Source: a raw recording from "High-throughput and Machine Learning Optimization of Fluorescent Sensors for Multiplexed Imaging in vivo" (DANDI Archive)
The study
The project optimizes genetically encoded calcium indicators and asks how well they report neuronal activity in vivo. Neurons in the primary visual cortex of living mice expressed one green (eGCaMP2+ or jGCaMP7s) or red (jRGECO1a or jRCaMP1b) sensor; several fields and depths per mouse were filmed by two-photon microscopy.

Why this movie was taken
It is one of many recordings made to compare sensors, not chosen for what it shows, and may be uneventful. Mouse G05 (P90D, sex unknown), jGCaMP7s (file identifier: AAV9, day 30), site 1, field 2, 130 µm deep, spontaneous activity, no visual stimulus. jGCaMP7s brightens as calcium rises with firing. Left: fluorescence, gray, fixed contrast. Right: same field, dF/F against each pixel's 25th percentile in this clip, black -12.8% to white +107.1%, smoothed, dim pixels damped; fine flickering grain is noise. The 150 frames cover 0 to 59.6 s, 0.4 s apart, each averaging 12 raw frames (30 Hz), so faster changes are blurred. It is an excerpt (raw frames 6784-8583 of 9640), resized from 512 to 384 px. No motion or bleaching correction; scale not recorded; the picture may be rotated or mirrored.

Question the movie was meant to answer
Does fluorescence change during spontaneous activity in this field and, if so, where, when and by how much?

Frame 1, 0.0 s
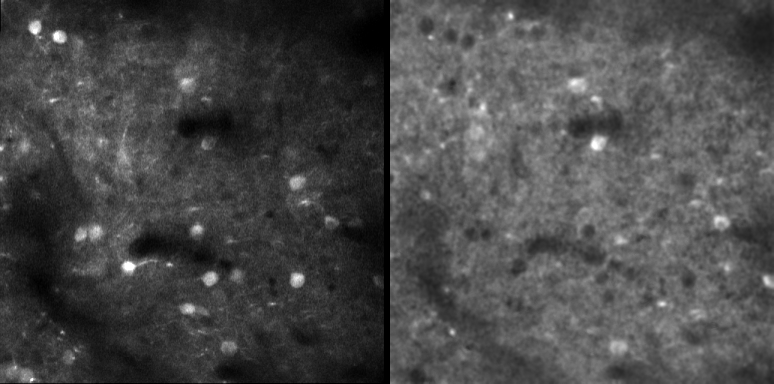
This is the living mouse visual cortex at 130 µm, probably upper layer 2/3, where somata sit in a dense neuropil of dendrites, axons and synapses. Blood vessels, which carry no sensor, cross it as dark bands. When a neuron fires, voltage-gated channels admit calcium, which binds jGCaMP7s and brightens it. Pumps and buffers then clear the calcium, but this sensitive sensor decays slowly, so a burst can outlast the firing itself. With no visual stimulus, the recording probes ongoing activity, which in awake or lightly anesthetized cortex often combines sparse firing in single cells with shared waves of input.

The network already appears active. A soma beside the upper vessel is dim in raw fluorescence yet near the top of the dF/F scale, so its calcium is well above its own baseline. A cell across that vessel, a few others and small spots, perhaps dendrites or boutons, are also raised. The neuropil sits about 33% above baseline almost everywhere, suggesting widespread input. Several of the brightest somata, including the one with a visible process, look dark in dF/F. Their high baseline makes any light added by the neuropil around them a small fraction, so their brightness probably reflects heavy expression or steadily high calcium rather than a current transient.

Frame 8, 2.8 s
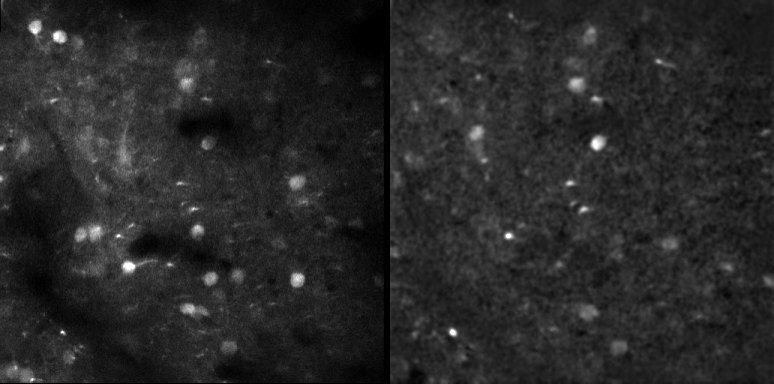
The shared input subsides while individual cells keep firing in turn. Neuropil calcium is highest at 0-0.4 s (about 33%), dips to 19% at 0.8 s, recovers to about 25% at 1.2-2.0 s, then falls to 6% by 2.8 s. The bright inactive somata gain and lose only as much light as the tissue around them, as expected if they are overlaid by out-of-focus neuropil, and their own contrast holds steady. That rules out a change in laser gain and makes a focus shift unlikely. The signal probably sums activity in many axons and dendrites.

Somatic activity is staggered. The cell beside the upper vessel stays high throughout, through continued firing, slow sensor decay or both. Its neighbour across the vessel peaks by about 0.4-0.8 s and fades slightly. A cell to one side rises by 1.6 s, peaks near 2 s and is declining, while another, beyond the neighbour, appears by 2.4 s. Short bright segments, probably dendrites or axons, light up at different times, one pair by 0.8 s and an adjacent one by 2.4 s, without a visible active parent soma.

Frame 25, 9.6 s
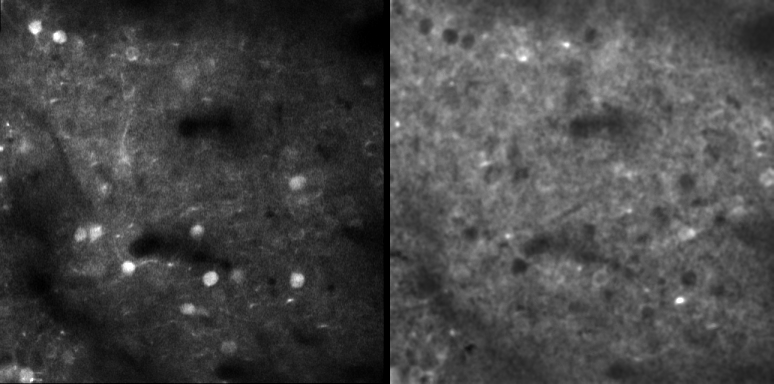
The somatic activity dies away, and after one brief surge the neuropil goes quiet before a new wave of shared input arrives. Neuropil calcium jumps to about 18% at 3.6 s and is back at baseline by 4.4 s. The cell beside the upper vessel fades from about 4 s to near baseline by 8.4 s; its neighbour across the vessel and the cell to the side fade too. Such gradual loss fits firing that has tapered off, with extrusion and slow calcium unbinding from jGCaMP7s stretching the tail. Short dendrite- or axon-like segments meanwhile light up at different times, including a bright spot that appears abruptly at 6.8 s, about 100% above its surroundings, and persists.

Between 8.8 and 9.6 s the neuropil climbs in two steps to about 30% above baseline almost everywhere. Sensor-free vessels and many strongly labelled somata stand out dark against it. The labelled somata receive the same added light as their surroundings but show it as a small fraction of a high baseline, so they have no clear transient of their own. A ring-shaped soma in the upper tissue and a dim soma between two labelled cells also brighten, the ring reflecting sensor excluded from the nucleus. The labelled somata and the vessel keep their contrast and outline, so a focus shift is not needed to explain the wave.

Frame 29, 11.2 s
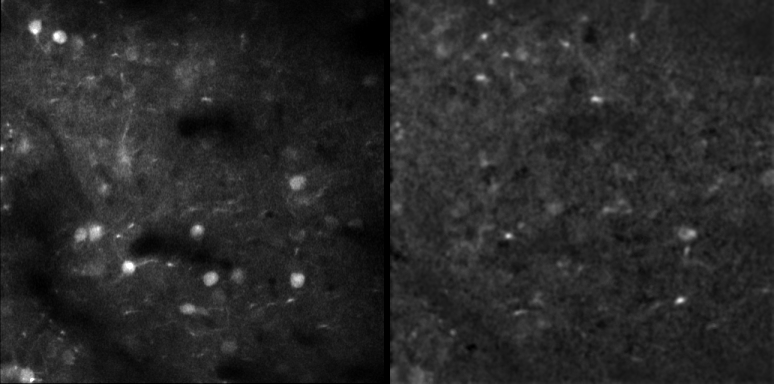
The wave of shared input wanes, leaving sparse activity in single cells and processes. Neuropil calcium drops from about 30% at 9.6 s to 18% at 10.0 s, lingers with a small rebound at 10.8 s, then falls to about 7% by 11.2 s. These steps are quicker than the somatic decays seen earlier. Calcium transients are known to be faster in small structures such as axons and dendrites (PMC10060165), so brief, modest events in fine processes could explain the speed. The dim soma beside the paired bright cells keeps the same contrast across the last step, so it only looks clearer because the glow around it has gone.

Individual cells follow their own timing. The ring-shaped soma fades steadily, consistent with reduced firing and calcium clearance. The dim soma between two strongly labelled cells, already raised at 9.6 s, has a second rise and is a clear ring by 10.8 s. It stays raised as the neuropil falls, so it probably fired itself. A short process below it, possibly its dendrite, is visible at 11.2 s. The persistent bright spot slowly weakens, while another beside the upper vessel is bright in the last frame, probably a separate event in a neurite.

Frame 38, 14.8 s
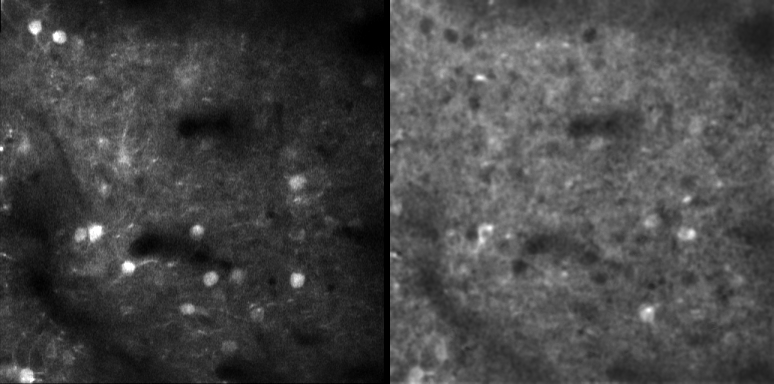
Two brief surges of shared input give way to a larger wave, while a different set of cells becomes active. Neuropil calcium rises to about 18% at 12.4 s, drops to 8% by 12.8 s, rises again to 20% at 13.2 s and falls to 7% at 14.0 s. It then climbs to 29% at 14.8 s. Such quick ups and downs suggest short, synchronous volleys in many fine processes. The inactive labelled somata keep their contrast throughout, and the vessel outline appears in dF/F only because the vessel lacks the neuropil's rise.

One cell of a strongly labelled pair gains a partial rim by 13.6 s and is clearly brighter, even in raw fluorescence, by 14.8 s. It probably fired, since it brightens well beyond its surroundings. A dim soma in the lower tissue emerges by 13.2 s and strengthens. The ring-shaped soma noted at 11.2 s fades, then rises again by 14.4 s, suggesting a second bout of firing. The soma beside the upper vessel brightens again by 13.6 s and stays modestly raised, probably through renewed weak firing.

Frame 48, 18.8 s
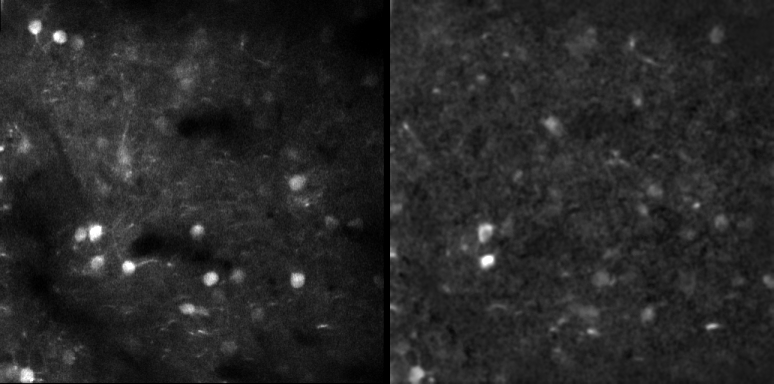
The shared wave reaches its peak and subsides while single cells fire in sequence. Neuropil calcium is highest at 15.6-16.0 s, about 40% above baseline, drops to 24% at 16.4 s, rebounds to about 30% at 17.2 and 18.0 s, and is near baseline by 18.8 s. The inactive labelled somata hold their contrast across these steps, so the fluctuations probably follow bursts of shared input.

A strongly labelled soma below the lower vessel, dark at 14.8 s, becomes a bright ring by 15.2 s and then fades, so heavy expression does not prevent a transient. Its centre looks filled in raw fluorescence, so calcium may have risen less, or later, in a sensor-containing nucleus. In the lower corner a labelled soma brightens strongly, and around 15.2-16.0 s a thin rim lights up around a dark profile larger than the neighbouring somata, perhaps neurites wrapping an unlabelled structure. The active cell of the other labelled pair stays high. Just below it, a dim soma appears by 15.6-16.0 s, peaks near 17.6 s and stays bright as the neuropil falls, evidence of its own firing. A soma at the end of the upper vessel lights up by 17.6 s and is fading by 18.8 s, probably after a brief burst.

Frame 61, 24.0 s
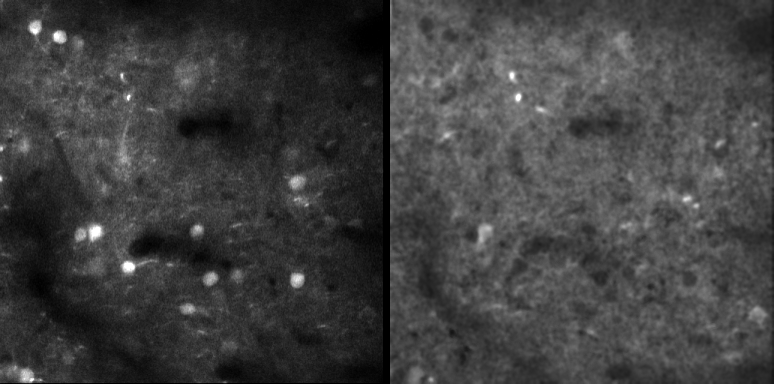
Between two waves of shared input, calcium activity is concentrated in small neuronal compartments. The neuropil stays low from 19.2 to 23.2 s, with only a minor rise to 6-9% around 20.4-21.2 s, while the soma beside the upper vessel fades. Near it, a compact spot and a short segment emerge together at 19.6 s, exceed about 100% dF/F by 20.0-20.4 s, then decline over several seconds, the segment more completely. They may be parts of one neuron's dendrite or axon crossing the plane, though no connection is visible. A third spot rises only by 23.2 s and strengthens, so it probably reflects a separate event.

The active cell of the labelled pair and the soma below it both dim, consistent with reduced firing and calcium clearance. The lower soma fades more completely, halving in about 3 s. By 24.0 s only a trace remains above the brightened tissue around it.

Between 23.2 and 24.0 s the neuropil climbs to about 25%, leaving vessels and several somata dark. Renewed shared input is the likeliest cause, because inactive labelled somata and the vessel keep their contrast and outline.

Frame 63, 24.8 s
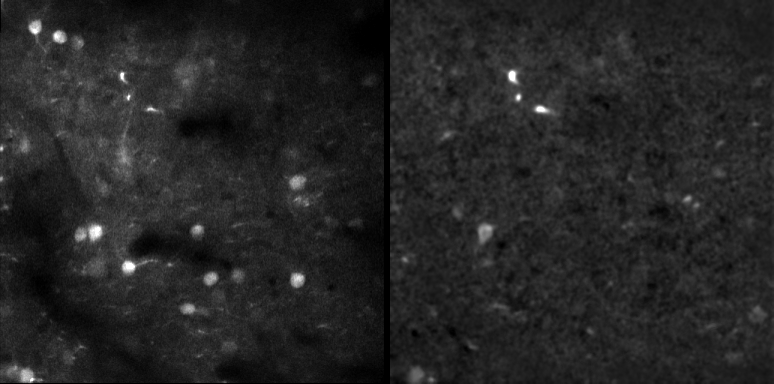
Two small neuronal compartments become active together again as the shared wave subsides. The compact spot and the short segment near the upper vessel, which had dimmed after their joint event at about 20 s, both brighten sharply by 24.4 s, even in raw fluorescence, and stay at the top of the dF/F scale at 24.8 s. This second paired rise strengthens the case that they belong to one dendrite or axon crossing the plane, although common input to two processes could also link them. The third spot, lying close to both, does not join the rise. It holds roughly the level it had reached before, so it is probably a separate process with its own calcium signal.

Neuropil calcium falls from about 25% to 14% by 24.4 s and 5% by 24.8 s, while the active cell of the labelled pair stays moderately raised. The fall is much faster than that of active somata. Brief events in fine processes probably clear sooner, as the inactive labelled somata show no change in contrast that would mark refocusing.

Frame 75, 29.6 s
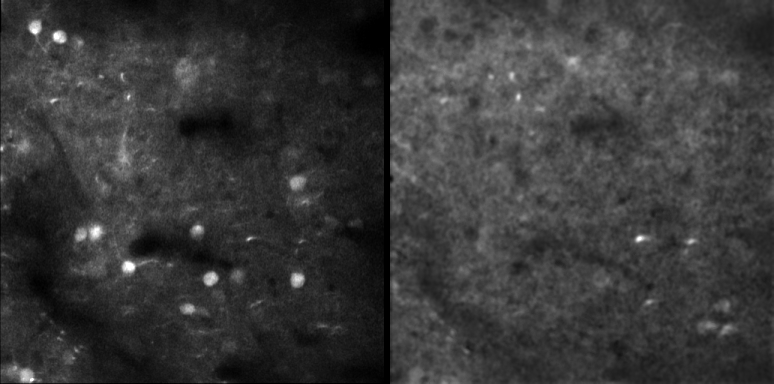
Activity moves through a succession of small neuronal compartments while somatic calcium clears. The compact spot and its partner segment stay near their peak until about 26.4 s and then decline together, strengthening the case for a shared source. The third spot dims by 26.4 s, then brightens by 27.2 s while they keep fading, supporting the idea that it is a separate process. The active cell of the labelled pair fades towards baseline, as expected if its firing has tapered off.

A row of tiny spots along the large vessel's edge appears by 26.4 s, perhaps boutons of one axon, and weakens by 29.6 s. Another segment in the upper tissue brightens by 28.0 s. Beside the end of the lower vessel, a short process emerges then, peaks around 28.4-28.8 s and gains a neighbour.

The neuropil rises to about 16% at 27.2 s, is back near baseline by 28.0 s and, after smaller fluctuations, reaches 19% at 29.6 s. These brief rises suggest short volleys of shared input to fine processes, since the inactive labelled somata keep their contrast.

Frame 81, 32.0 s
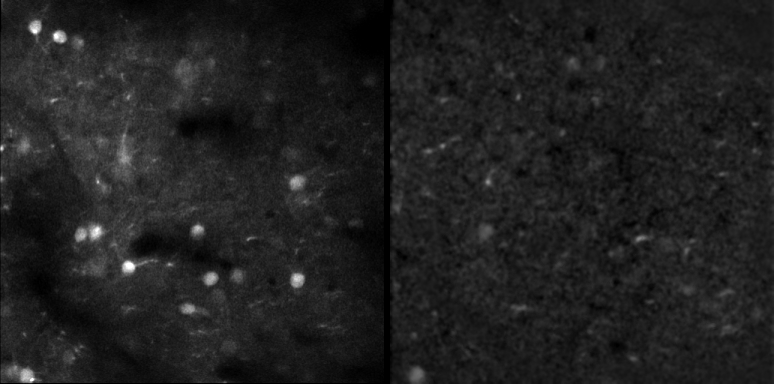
The shared input peaks and then collapses, exposing activity in a new set of cells and processes. Neuropil calcium dips slightly, surges to about 34% at 30.8 s with vessels and some labelled somata left dark, then falls to 16% at 31.2 s and to baseline by 32.0 s. That is far faster than the 2-3 s half-decay of somatic transients here, so the wave probably reflects brief, modest events in many fine processes. The dim soma by the upper paired cells keeps its contrast through the fall, which argues against refocusing.

A beaded process in the upper tissue emerges abruptly at 31.2 s, its swellings bright together, then fades a little. It is probably an axon with boutons carrying one event. Another short process appears only at 32.0 s. A strongly labelled soma in the lower corner rises from about 30.4 s and stays raised as the neuropil falls, so it probably fired. The active cell of the labelled pair shows no new rise and remains slightly raised on its slow decay. The process beside the lower vessel fades over these 2.4 s, consistent with calcium clearance.

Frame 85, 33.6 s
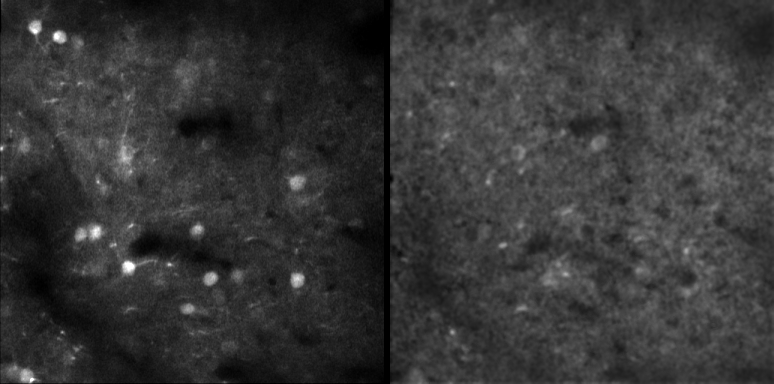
Scattered small compartments become active during a quiet spell, and then another broad wave arrives. The neuropil stays at baseline until 33.2 s. A short process below the lower vessel, faint at first, strengthens by 32.8 s and gains a neighbouring segment, while other spots and segments emerge around that vessel. They are probably axons or dendrites carrying early, sparse input. The beaded process fades, consistent with calcium clearance.

Neuropil calcium then jumps by about 20% of baseline between 33.2 and 33.6 s, leaving both vessels and several labelled somata dark. jGCaMP7s can rise this fast, so synchronous input is the likeliest cause. The inactive labelled somata keep their contrast and the vessel its outline, and the short segments are partly masked by the brighter tissue around them. A soma beneath the upper vessel and a second ring-shaped soma stand out above the raised neuropil, by about 25% and 15%. They probably fired with the wave.

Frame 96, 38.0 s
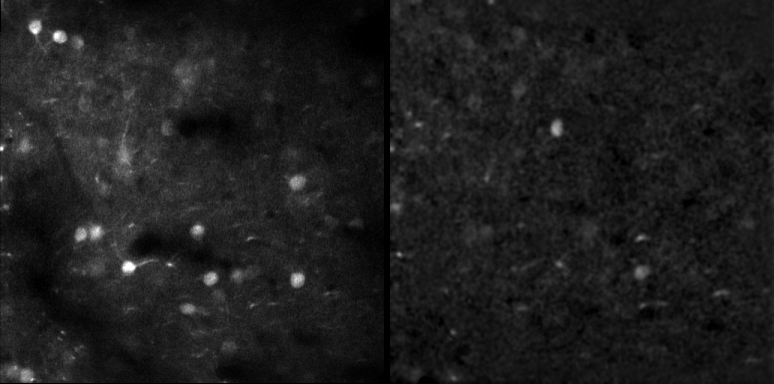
The network goes through another wave of shared input, and this time several somata fire around its rise. The neuropil falls to near baseline by 34.8 s, jumps to 21% at 35.2 s, peaks at about 30% at 35.6-36.0 s and subsides steadily to baseline by 38.0 s. This two-second decline is gradual enough for jGCaMP7s decay.

A soma at one end of the upper vessel, faint at 35.2 s, reaches the top of the dF/F scale by 35.6 s and also brightens in raw fluorescence. It stays high as the neuropil fades, so it probably fired a strong burst, with calcium clearing slowly. A soma in the upper tissue and another beyond the lower vessel follow a similar, weaker course, consistent with shared drive recruiting a few cells. The short process beside the end of the lower vessel, active near 28.8 s, also brightens again at 35.6 s.

The two somata that appeared at 33.6 s remain faintly visible at 34.4 s, which favours firing. Spots and a curved segment near the tissue's side light up by then, before this wave, and fade over seconds, probably a separate axonal or dendritic event.

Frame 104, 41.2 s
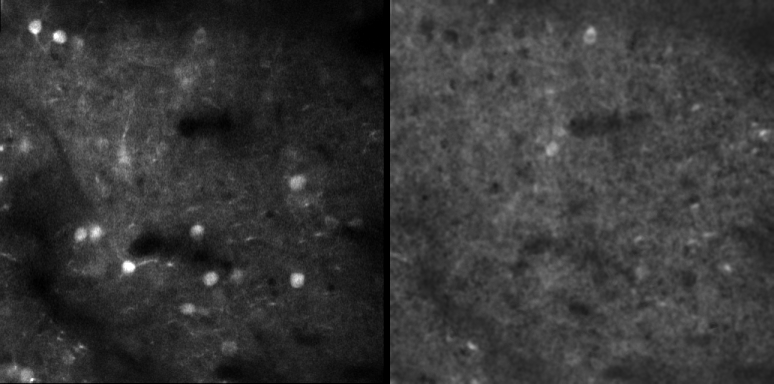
Two somata become active before the next broad wave, while an earlier burst clears. The cell at the end of the upper vessel fades over about 3 s, fitting tapered firing with calcium extrusion and slow jGCaMP7s unbinding. Just beside it, a separate ring-shaped soma steps up at 40.4 s while the first is still faintly visible, so this is a second cell and not the first one displaced. Another ring-shaped soma in the upper tissue emerges by 39.2 s, strengthens gradually and is visible in raw fluorescence by 41.2 s. Both rise while the neuropil is quiet, which favours their own firing.

Several processes brighten at slightly different times and then weaken: segments beyond the lower vessel by 38.8 s, and a spot in the lower tissue at 39.2-39.6 s. They are probably scattered axonal or dendritic events.

Between 40.8 and 41.2 s the neuropil rises broadly from about 5% to 19%, leaving vessels and some somata dark. Synchronous input is the likeliest cause, because the vessel keeps its shape in raw fluorescence and the inactive labelled somata keep their contrast.

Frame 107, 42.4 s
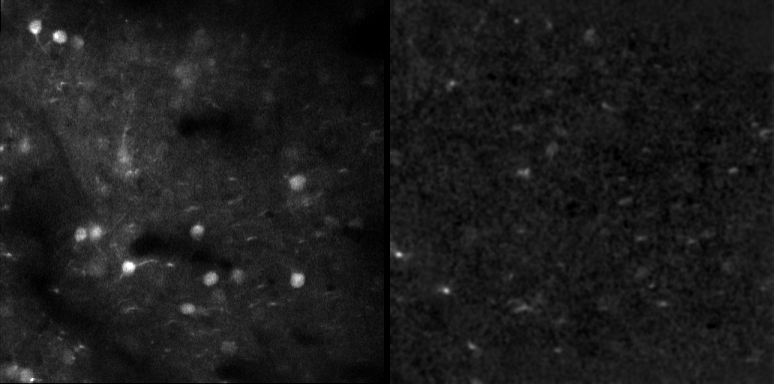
The shared wave winds down, leaving activity mainly in small neuronal compartments. Neuropil calcium declines in successive steps over 1.2 s, from about 19% to baseline, and the dark vessel outlines disappear from dF/F with it, because they were visible only against the raised neuropil. The steps are quicker than somatic decays, as expected for small events in thin processes. The dim soma beside the upper paired cells keeps the same contrast, so no refocusing is needed.

The ring-shaped soma beside the upper vessel's end and the one in the upper tissue fade gradually to faint traces. Each loses about half its signal in roughly 1 s, fitting the end of a modest bout of firing and calcium clearance.

Two compact spots toward the tissue's side emerge by 41.6 s and remain bright as the neuropil falls. A short double spot then appears by 42.0 s, just below the soma with the long process. It is probably a nearby dendrite or axon carrying its own event.

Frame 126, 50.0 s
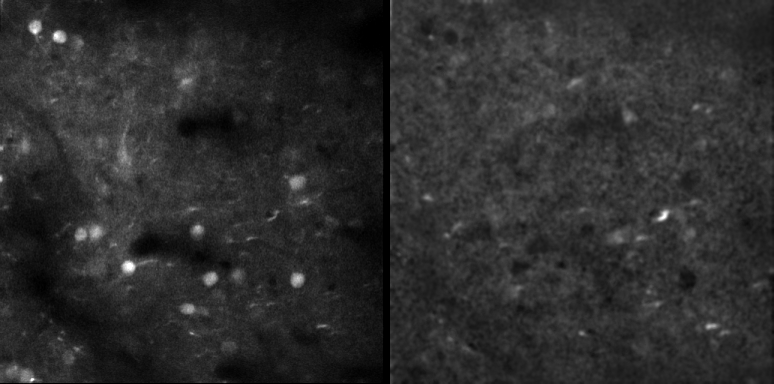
A small neuronal compartment undergoes a strong, lasting calcium rise, and other processes and one soma become active alongside it. The compartment, a short segment near the right-hand labelled soma, is absent at 43.6 s but tops the dF/F scale and stands out in raw fluorescence by 44.8 s. It is still bright at 50.0 s, fitting a strong burst in an axon or dendrite followed by slow jGCaMP7s decay. A second segment, the process beside the end of the lower vessel that was active near 28.8 and 35.6 s, brightens at 45.2 s and fades sooner, so it is probably a separate event. A third, in the upper tissue, also rises at 45.2 s.

The strongly labelled soma below the lower vessel, dark at 44.8 s, forms a ring at 46.4 s, peaks near 47.2 s and fades by 48.8 s, probably a second firing bout. A cell at the end of the upper vessel, opposite the one that fired at 35.6 s, stays modestly raised from 46.4 s.

The neuropil fluctuates by less than 10% around baseline, with its lowest point at 46.0 s, and reaches only about 11% by 50.0 s, so shared input is weak.

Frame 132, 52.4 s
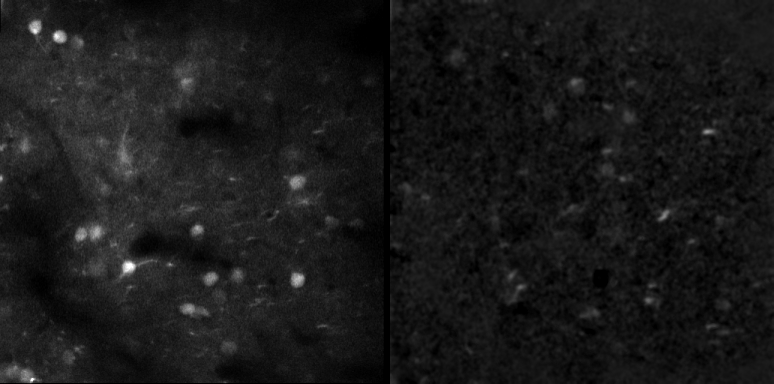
A small burst of shared input rises and dies away, with several dim somata active around its peak. Neuropil calcium falls at 50.4 s, rebounds to about 10-12% at 50.8-51.2 s, then declines to baseline by 52.4 s. A soma below the upper paired cells is raised by 50.8 s. By 51.2 s others are raised around the upper vessel and beside a strongly labelled soma in the lower tissue. They remain visible as the neuropil falls, fitting recruitment by common drive followed by slow jGCaMP7s decay. The labelled cells that are not active hold steady from frame to frame, so a sudden focus shift is unlikely to have revealed them.

The strongly labelled soma below the lower vessel darkens progressively. It was already dark just before its bout at 46.4 s, so it is probably returning to a low resting level after repeated activity had raised its reference. Slow bleaching or drift may add to this.

The bright segment near the right-hand labelled soma keeps shrinking and fading, as expected from calcium clearance. A separate compact spot in the upper tissue appears at 52.4 s, just as this interval ends.

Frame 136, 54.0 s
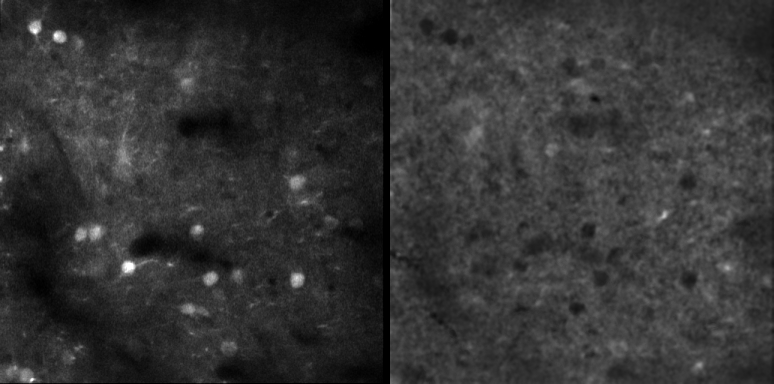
The network passes through a brief quiet trough, then a new wave of shared input builds. Neuropil calcium reaches its low at 52.8 s, barely recovers by 53.2 s, then climbs in two steps to about 16% at 54.0 s, with vessels and many strongly labelled somata left dark. Recruitment of many axons and dendrites is the likeliest cause. The labelled soma below the lower vessel loses its deep deficit by 53.6 s because light from the rising neuropil is added over it, while it stays darker than the tissue around it. Inactive labelled somata change with their surroundings in the same way.

The dim somata of the last wave mostly fade before this rise, consistent with calcium clearance. The compact spot in the upper tissue stays bright through the trough, then weakens. The segment near the right-hand labelled soma persists, while a neighbouring process is clear only at 53.2-53.6 s. New spots toward the tissue's side and in the lower tissue stand out at 54.0 s, probably neurites joining the wave.

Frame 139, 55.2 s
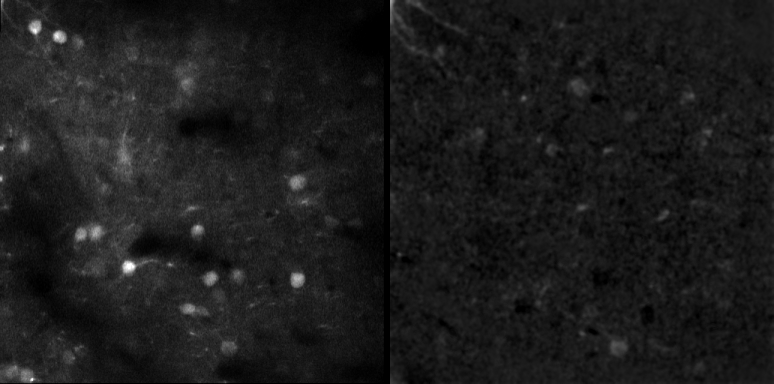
The shared wave collapses, and a set of fine neurites and a few somata stand out as it goes. Neuropil calcium drops from about 16% to 3% by 54.4 s, rebounds slightly at 54.8 s and is at baseline by 55.2 s. The first step is much quicker than somatic decay, as earlier neuropil falls were, and probably reflects clearance of brief events in thin processes.

Long, branching processes around the upper paired cells, barely hinted at by 54.8 s, are bright along their lengths at 55.2 s. They are probably dendrites or axons, possibly of a neuron outside the field, filled by calcium during a burst. The labelled cells beside them keep their brightness, which makes refocusing less likely.

A soma in the lower tissue emerges by 54.4 s and one above the upper vessel is clearer by 54.8 s. Both outlast the neuropil, favouring their own firing. A short segment above the lower vessel appears by 54.8 s and strengthens, while the one near the right-hand labelled soma keeps fading. The spots seen at 54.0 s also weaken.

